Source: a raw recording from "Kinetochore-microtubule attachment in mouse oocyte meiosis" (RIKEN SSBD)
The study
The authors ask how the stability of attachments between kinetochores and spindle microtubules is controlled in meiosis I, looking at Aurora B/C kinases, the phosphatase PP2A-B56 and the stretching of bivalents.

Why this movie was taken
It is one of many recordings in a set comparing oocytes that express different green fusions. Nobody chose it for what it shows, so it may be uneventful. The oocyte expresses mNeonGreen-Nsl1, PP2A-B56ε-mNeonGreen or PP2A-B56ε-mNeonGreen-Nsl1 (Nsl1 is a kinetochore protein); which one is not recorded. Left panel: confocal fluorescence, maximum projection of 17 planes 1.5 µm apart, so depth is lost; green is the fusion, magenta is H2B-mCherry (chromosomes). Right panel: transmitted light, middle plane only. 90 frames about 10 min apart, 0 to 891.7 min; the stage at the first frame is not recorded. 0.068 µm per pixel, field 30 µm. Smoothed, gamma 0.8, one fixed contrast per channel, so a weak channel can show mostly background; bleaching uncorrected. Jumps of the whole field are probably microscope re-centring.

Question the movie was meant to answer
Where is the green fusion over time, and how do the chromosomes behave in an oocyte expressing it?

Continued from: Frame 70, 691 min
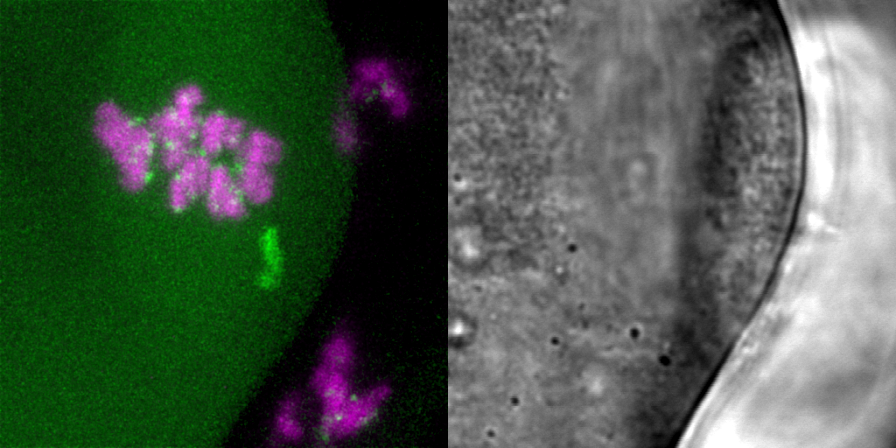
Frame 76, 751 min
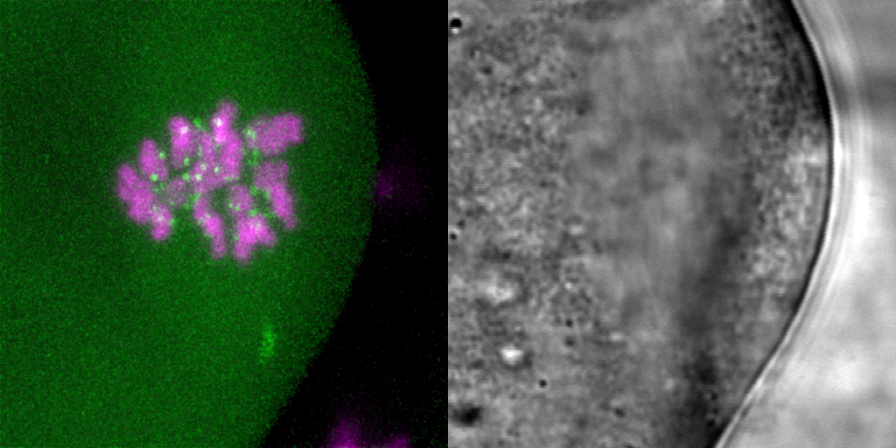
The oocyte remains in meiosis II, but its loose plate opens into a rosette: many fusion-marked kinetochores face the interior while chromosome arms point outward. Between 691 and 731 min the group deepens from roughly 9 to 13 µm along the presumed spindle axis, at nearly constant breadth, then draws back to about 10-11 µm by 751 min. Sister chromatids joined near their kinetochores, with microtubules pushing on their arms, could take this form. The plate may also be tilting toward face-on, so the projection does not prove lost alignment. No two sets separate, so anaphase II has not begun.

The fusion-rich rod dims at 701 min, is brightest at 721-731 min, then shrinks and fades while moving away from the oocyte's chromosomes by 741-751 min. It shifts along the cortex together with the polar-body chromatin, which fades at the same time. That shared motion fits a midbody remnant tied to the polar-body boundary, leaving the imaged depth, better than a spindle-pole structure; disassembly is unproven. Kinetochore spots persist.

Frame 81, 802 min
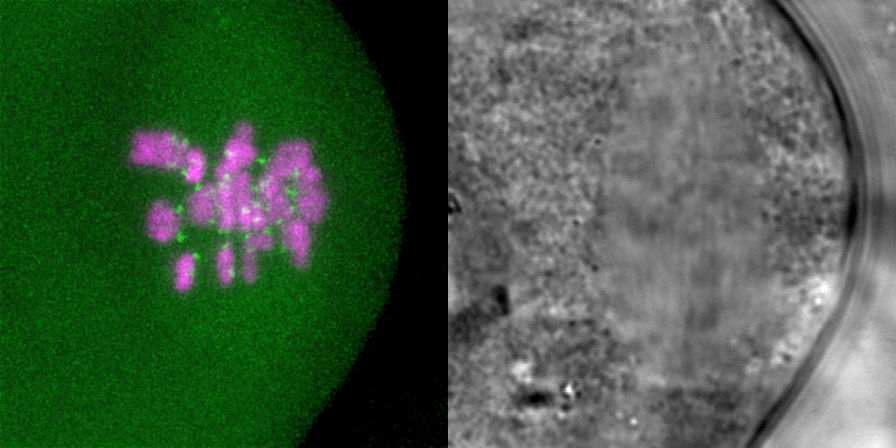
The oocyte stays in meiosis II, with a bipolar-looking spindle but a disordered plate. The rosette opens further by 761 min, when a few chromosomes stand apart on one side of the main row, and they remain there through 802 min. Their kinetochores face the row and their arms point toward the presumed pole. This is the reverse of anaphase, where kinetochores would lead, so microtubules are probably pushing on the arms while kinetochores stay unsettled or unevenly attached. On the opposite side, one chromosome moves poleward by 771 min, kinetochore still facing inward, and rejoins the group by 781 min.

A granule-free zone about 20 µm long, with faint streaks along the oocyte surface, suggests the spindle still lies side-on. This weakens the earlier idea that the rosette was a plate tilting face-on. Intact sister cohesion cannot be confirmed.

The fusion-rich rod is barely visible at 761 min and then absent, by disassembly or by leaving the imaged depth. Kinetochore spots persist.

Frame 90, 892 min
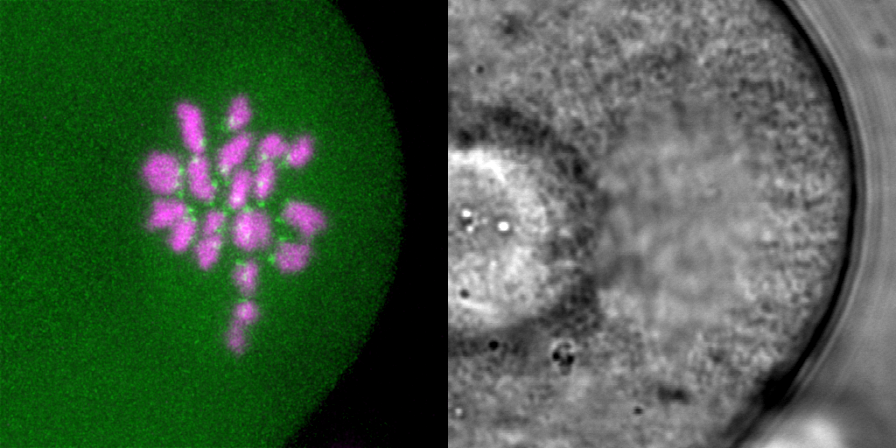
The oocyte is still in meiosis II, but its plate gives way to a spaced rosette. Chromosomes spread from 822 min, and by 852 min most stand apart, many with arms outward and kinetochores inward; this pattern then holds. Microtubules may be pushing arms away while kinetochores lack stable biorientation. The granule-free zone also becomes shorter and rounder, which revives the possibility, discounted at 802 min, that the spindle is turning end-on; a contracting or disorganised spindle fits too.

One dim, two-lobed chromosome, or close pair, stands clear of the group by 852 min, about 8 µm from its centre, reaches about 10 µm at 882 min, then partly returns, so its attachments are probably changing.

Roughly 18-20 bodies are now countable, close to the 20 paired-chromatid chromosomes expected, arguing against wholesale sister separation. No anaphase II occurs by the end. A large vacuole-like body approaches the spindle, perhaps reflecting oocyte deterioration. The fusion persists at kinetochores, its identity unresolved.

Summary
The oocyte resumes meiosis from prophase arrest: the fusion floods the chromatin at 30 min, and the nuclear envelope and nucleolus are gone by 40 min. Condensed bivalents separate from one another by 120 min and form a prometaphase belt by 170 min. Opposed microtubule pulling, inferred because microtubules are unlabelled, then draws homologous kinetochores apart while chiasmata hold the arms together, and many bivalents share an axis by 230 min. Several bivalents keep leaving and rejoining a loose plate until 411 min, as expected if attachments are remade or pulling is unequal. Homologues separate between 431 and 441 min, kinetochores mostly leading, probably after separase cleaves arm cohesin. An unusually large first polar body forms from 451 min, though abscission is not proven. The oocyte's chromosomes stay condensed, gather into a loose band by 571 min and form their neatest row at 631 min. They open into a rosette by 751 min, most stand apart by 852 min, and no anaphase II occurs by 892 min.

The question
The movie answers this partly. The fusion marks presumed centromeric clusters before envelope breakdown, coats all chromatin briefly at 30-40 min, then returns to kinetochores by 50 min. Kinetochore spots brighten almost threefold from 60 to 421 min, while the diffuse signal falls more than tenfold on this display's scale by 351 min; bleaching cannot explain the gain. PP2A-B56 accumulates at kinetochores during mouse meiosis I (PMC7072534), but Nsl1 loading would also fit. Spots lose about half their signal between 441 and 451 min at unchanged H2B signal, suggesting partial release at anaphase. In meiosis II the spots stay at that lower level while the oocyte's diffuse signal rises steadily to 892 min. Bivalents biorient and homologues separate without visible laggards in the gap, although alignment stays imperfect. Unknown construct identity and the lack of an uninjected control prevent attributing any behaviour to the fusion.

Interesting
First, anaphase I begins while one chromosome body projects about 3 µm beyond the plate (371-431 min). It has about half the H2B signal of the bivalent that swung in there at 351 min and a kinetochore clearly only at its outer tip, so it is probably one homologue of an unevenly stretched bivalent. The checkpoint may sense attachment rather than position. I am confident of the displacement, less so of the partner, which overlap hides. Imaging Mad2 with labelled microtubules and 3D kinetochore tracking would test this.

Second, the meiosis II plate loosens into a rosette with kinetochores inward and arms outward (751-892 min). Attachments may be failing while microtubules push arms outward, or the spindle may be tilting; the nearby vacuole-like body also suggests deterioration. The arrangement is clear, its cause uncertain. Labelled tubulin in 3D, cold-stable fibre assays and comparison with uninjected oocytes would help.

Third, a rod rich in fusion but lacking H2B, 4-5 µm long, is visible between 641 and 761 min and moves along the cortex with the polar-body chromatin. It is probably a midbody remnant drifting through the imaged depth: in two other oocytes of this set, bright fusion bodies appear between the separating homologues or the two cells and stay at the polar-body boundary. No midzone signal was seen in this oocyte, so a cytoplasmic aggregate is not excluded. Staining for midbody tubulin, Mis12-complex partners and B56 would distinguish these.

